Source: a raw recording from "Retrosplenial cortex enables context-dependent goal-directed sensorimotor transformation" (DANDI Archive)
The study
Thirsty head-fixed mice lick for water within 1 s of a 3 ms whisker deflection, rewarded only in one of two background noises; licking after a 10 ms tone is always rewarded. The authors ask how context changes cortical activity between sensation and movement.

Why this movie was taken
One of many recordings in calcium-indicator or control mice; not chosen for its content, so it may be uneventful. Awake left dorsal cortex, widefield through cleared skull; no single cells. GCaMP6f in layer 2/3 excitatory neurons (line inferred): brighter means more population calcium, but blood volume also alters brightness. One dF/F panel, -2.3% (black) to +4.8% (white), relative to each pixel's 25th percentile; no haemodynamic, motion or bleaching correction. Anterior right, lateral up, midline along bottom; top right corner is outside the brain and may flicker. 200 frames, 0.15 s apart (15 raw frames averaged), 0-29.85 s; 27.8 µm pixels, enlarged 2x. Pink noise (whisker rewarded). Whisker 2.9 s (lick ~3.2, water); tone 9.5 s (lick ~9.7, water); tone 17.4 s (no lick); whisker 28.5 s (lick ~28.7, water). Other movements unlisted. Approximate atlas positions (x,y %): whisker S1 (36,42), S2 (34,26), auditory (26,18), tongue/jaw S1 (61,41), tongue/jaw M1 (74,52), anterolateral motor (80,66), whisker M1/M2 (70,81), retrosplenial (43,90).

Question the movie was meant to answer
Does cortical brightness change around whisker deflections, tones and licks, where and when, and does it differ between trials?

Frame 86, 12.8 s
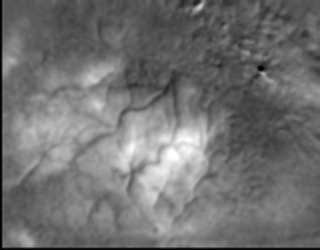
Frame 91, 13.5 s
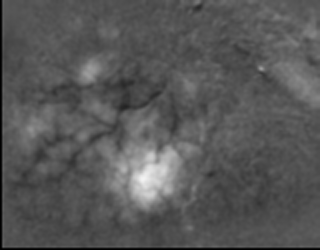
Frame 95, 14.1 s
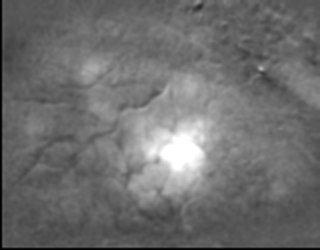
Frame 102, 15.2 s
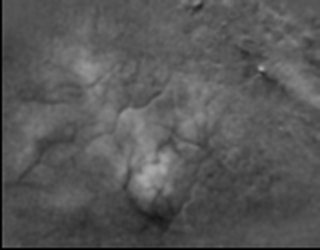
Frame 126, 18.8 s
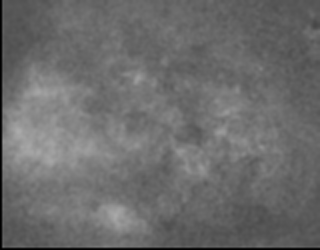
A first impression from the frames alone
One of the strongest focal calcium bursts is not followed by a new dark arterial tree. Seen in frames: the forelimb burst at 14.1-14.5 s exceeds the display limit, yet about 2 s later (around 16.2 s) there is no dark lateral tree, only a branchless dim area farther medial. After the first two licks the tree darkened strongly at that delay, with the deepest loss centred on tongue/jaw and forelimb cortex rather than on the late hindlimb/trunk calcium peak. Established knowledge: local activity normally dilates nearby arteries, and movement and neuromodulators also alter vessel tone. Inference: this large dilation may track licking, whole-body effort or arousal more than local layer 2/3 calcium. Refractory vessels still relaxing from the earlier lick are an alternative.

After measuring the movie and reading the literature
Limb-cortex calcium burst without the usual artery darkening
One short, intense calcium flash in a mouse's limb cortex was not followed by the wide artery darkening seen after two drinking bouts, but it was also smaller overall, and across 29 bursts in four mice brighter bursts generally did precede darker arteries, so ordinary blood-flow coupling may be enough to explain it.

Stated first: the test this idea needs, separating limb activity from licking, pupil and paw movement with a separate blood measurement, cannot be run here, and the cross-mouse check that could be run went largely against the first reader's inference.

Blood absorbs the imaging light, so a filling artery looks dark. In this mouse the lateral surface arteries turn black about 1-2 s after two of two fully visible drinking bouts. One intense calcium flash in probable forelimb cortex at 14.1 s had no such sequel: lateral artery contrast fell to -0.75 and -0.98 after the licks but averaged +0.19 at 15.0-16.7 s and stayed there after motion stopped. So the observation holds, with corrections. Small branches in the forelimb zone stayed dark to about 16 s, though they were as dark before the burst. And the flash was strong only in peak: its whole-image rise was about half that of the licks, and trunk cortex did not rise above its already raised level.

That the tree is blood is well supported, since a GFP mouse shows it after two of two rewarded licks. What drives it is untested. In this clip a corner brightening tied to drinking predicted the lateral arteries best (+0.15 predicted, +0.19 seen; forelimb calcium -0.57). But it was chosen after the fact, two events dominate, it fails for forelimb branches, and it did not carry over: in RD055 limb calcium fitted better (R2 0.63 against 0.34), in RD041 the midline version did not beat its shift null, and in RD047 the corner had the wrong sign.

Across 29 bursts in four mice, larger peaks preceded darker arteries (rho -0.57), as ordinary coupling expects. Of the six brightest, four were followed by strong darkening and two were not (this one and RD055 3.3 s). A whole-image rise of 0.97 or more was followed by it in five of five; below that, in two of 24. That cut is post hoc and the burst just under it (0.96) was not followed. RD055's rewarded licks gave no darker arteries than its unlisted-lick burst, and trees followed bursts with no listed lick in RD041 and RD055.

The best reading is therefore ordinary coupling to wide, lasting activity, with a brief focal flash falling short, about 50%. Linear calcium models still expect more darkening than was seen, so behavioural state (20%) and arteries still relaxing from lick 2 (15%) remain open.

The source-paper passages read cover the first 120 ms after stimuli and do not discuss this. Local plus shared, arousal-linked blood signals are already known in awake mice. What remains is one tidy example, and a warning not to read late dark areas as neural silence.

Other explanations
1. Dilation follows a licking/effort/arousal state rather than local calcium (first reader's inference), about 20%. For, RD039 only: a corner brightening (about 2-4% at licks 1, 2, 4; 0.66 at the burst; also seen in GFP) fits lateral contrast with R2 0.79 vs 0.62 forelimb, shift-null 95% 0.03, and predicts +0.15 at 15-16.7 s (observed +0.19); stable when either lick is dropped. Against: the marker was picked after the fact and two events dominate. It fails for forelimb branches (predicts +0.21, observed -0.27), and trunk calcium beats it medially (R2 0.85 vs 0.74). It did not generalise: in RD055 limb calcium wins (R2 0.63 vs 0.34 midline, 0.28 corner); in RD041 the midline marker's R2 0.60 is within its shift null (0.71), corner 0.28 vs 0.24; in RD047 midline 0.31 vs null 0.19, corner has the wrong sign. In GFP the corner explains R2 0.52.

2. Refractory or still-dilated arteries after lick 2, about 15%. For: contrast had not recovered at burst onset. Against: the lateral trunk relaxed through the burst rather than staying dilated; RD055's 3.3 s burst had no tree before it.

3. Motion, glow or display hides a tree, about 10%. Against: still absent at 15.6-17.4 s without motion; local contrast used.

4. Licking as the only trigger: counted against by the RD041 and RD055 trees with no listed lick, unless licks went unlisted.

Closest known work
Nearest opened: PMC4922613: cortical blood signal in awake mice = local part plus large shared part correlated with pupil. Same: a large signal not tied to one local area. Differs: visual cortex, no artery tree or calcium burst. What is left as new is a single example in a licking task.
PMC11931294 (opened): running first lowers haemoglobin in midline draining and meningeal veins, then raises it in pial vessels, in proportion to bout size. A possible identity for the corner brightening (inference). Differs: running, reflectance.
PMC8802326 (opened): movements drive much spontaneous blood signal; movement-driven artery dilation is blocked by local muscimol, which argues for local neural control and against the state-only reading. Differs: a guide.
PMC12119086 (opened): GFP shows movement-linked blood occlusion comparable to calcium sensors. Differs: mostly two-photon, running and visual stimuli.
PMC7713412 (abstract only): blood response adapts over repeated running bouts; rats, ultrasound.
PMC6493772 (abstract only): task-related blood responses scale with reward in monkey V1.

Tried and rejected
Corner or midline brightening as a general driver of artery darkening: did not generalise; my first draft leaned on it too much. RD055 as a clean repeat: rejected, because local artery contrast there does not separate lick from non-lick bursts. Tree as calcium inhibition: rejected, present in GFP. Forelimb calcium alone: predicts a lateral darkening not seen. Motion texture: R2 0.56, predicts -0.64 where +0.19 is seen. The 26.4 s dimming as another dilation: the tree's contrast stayed about +0.05, so more likely a calcium trough. One script failed and was rerun; PMC6800083 unavailable; a locomotion decoupling paper was not returned.

Processing: 0.15 s averaging and 0.8 px smoothing cannot remove a tree lasting about 1 s. The 25th-percentile baseline shifts absolute levels but not contrast changes. Clipping at both ends, lack of haemodynamic and motion correction, and the 30 s excerpt (no earlier history, selected clip) do limit the comparison.

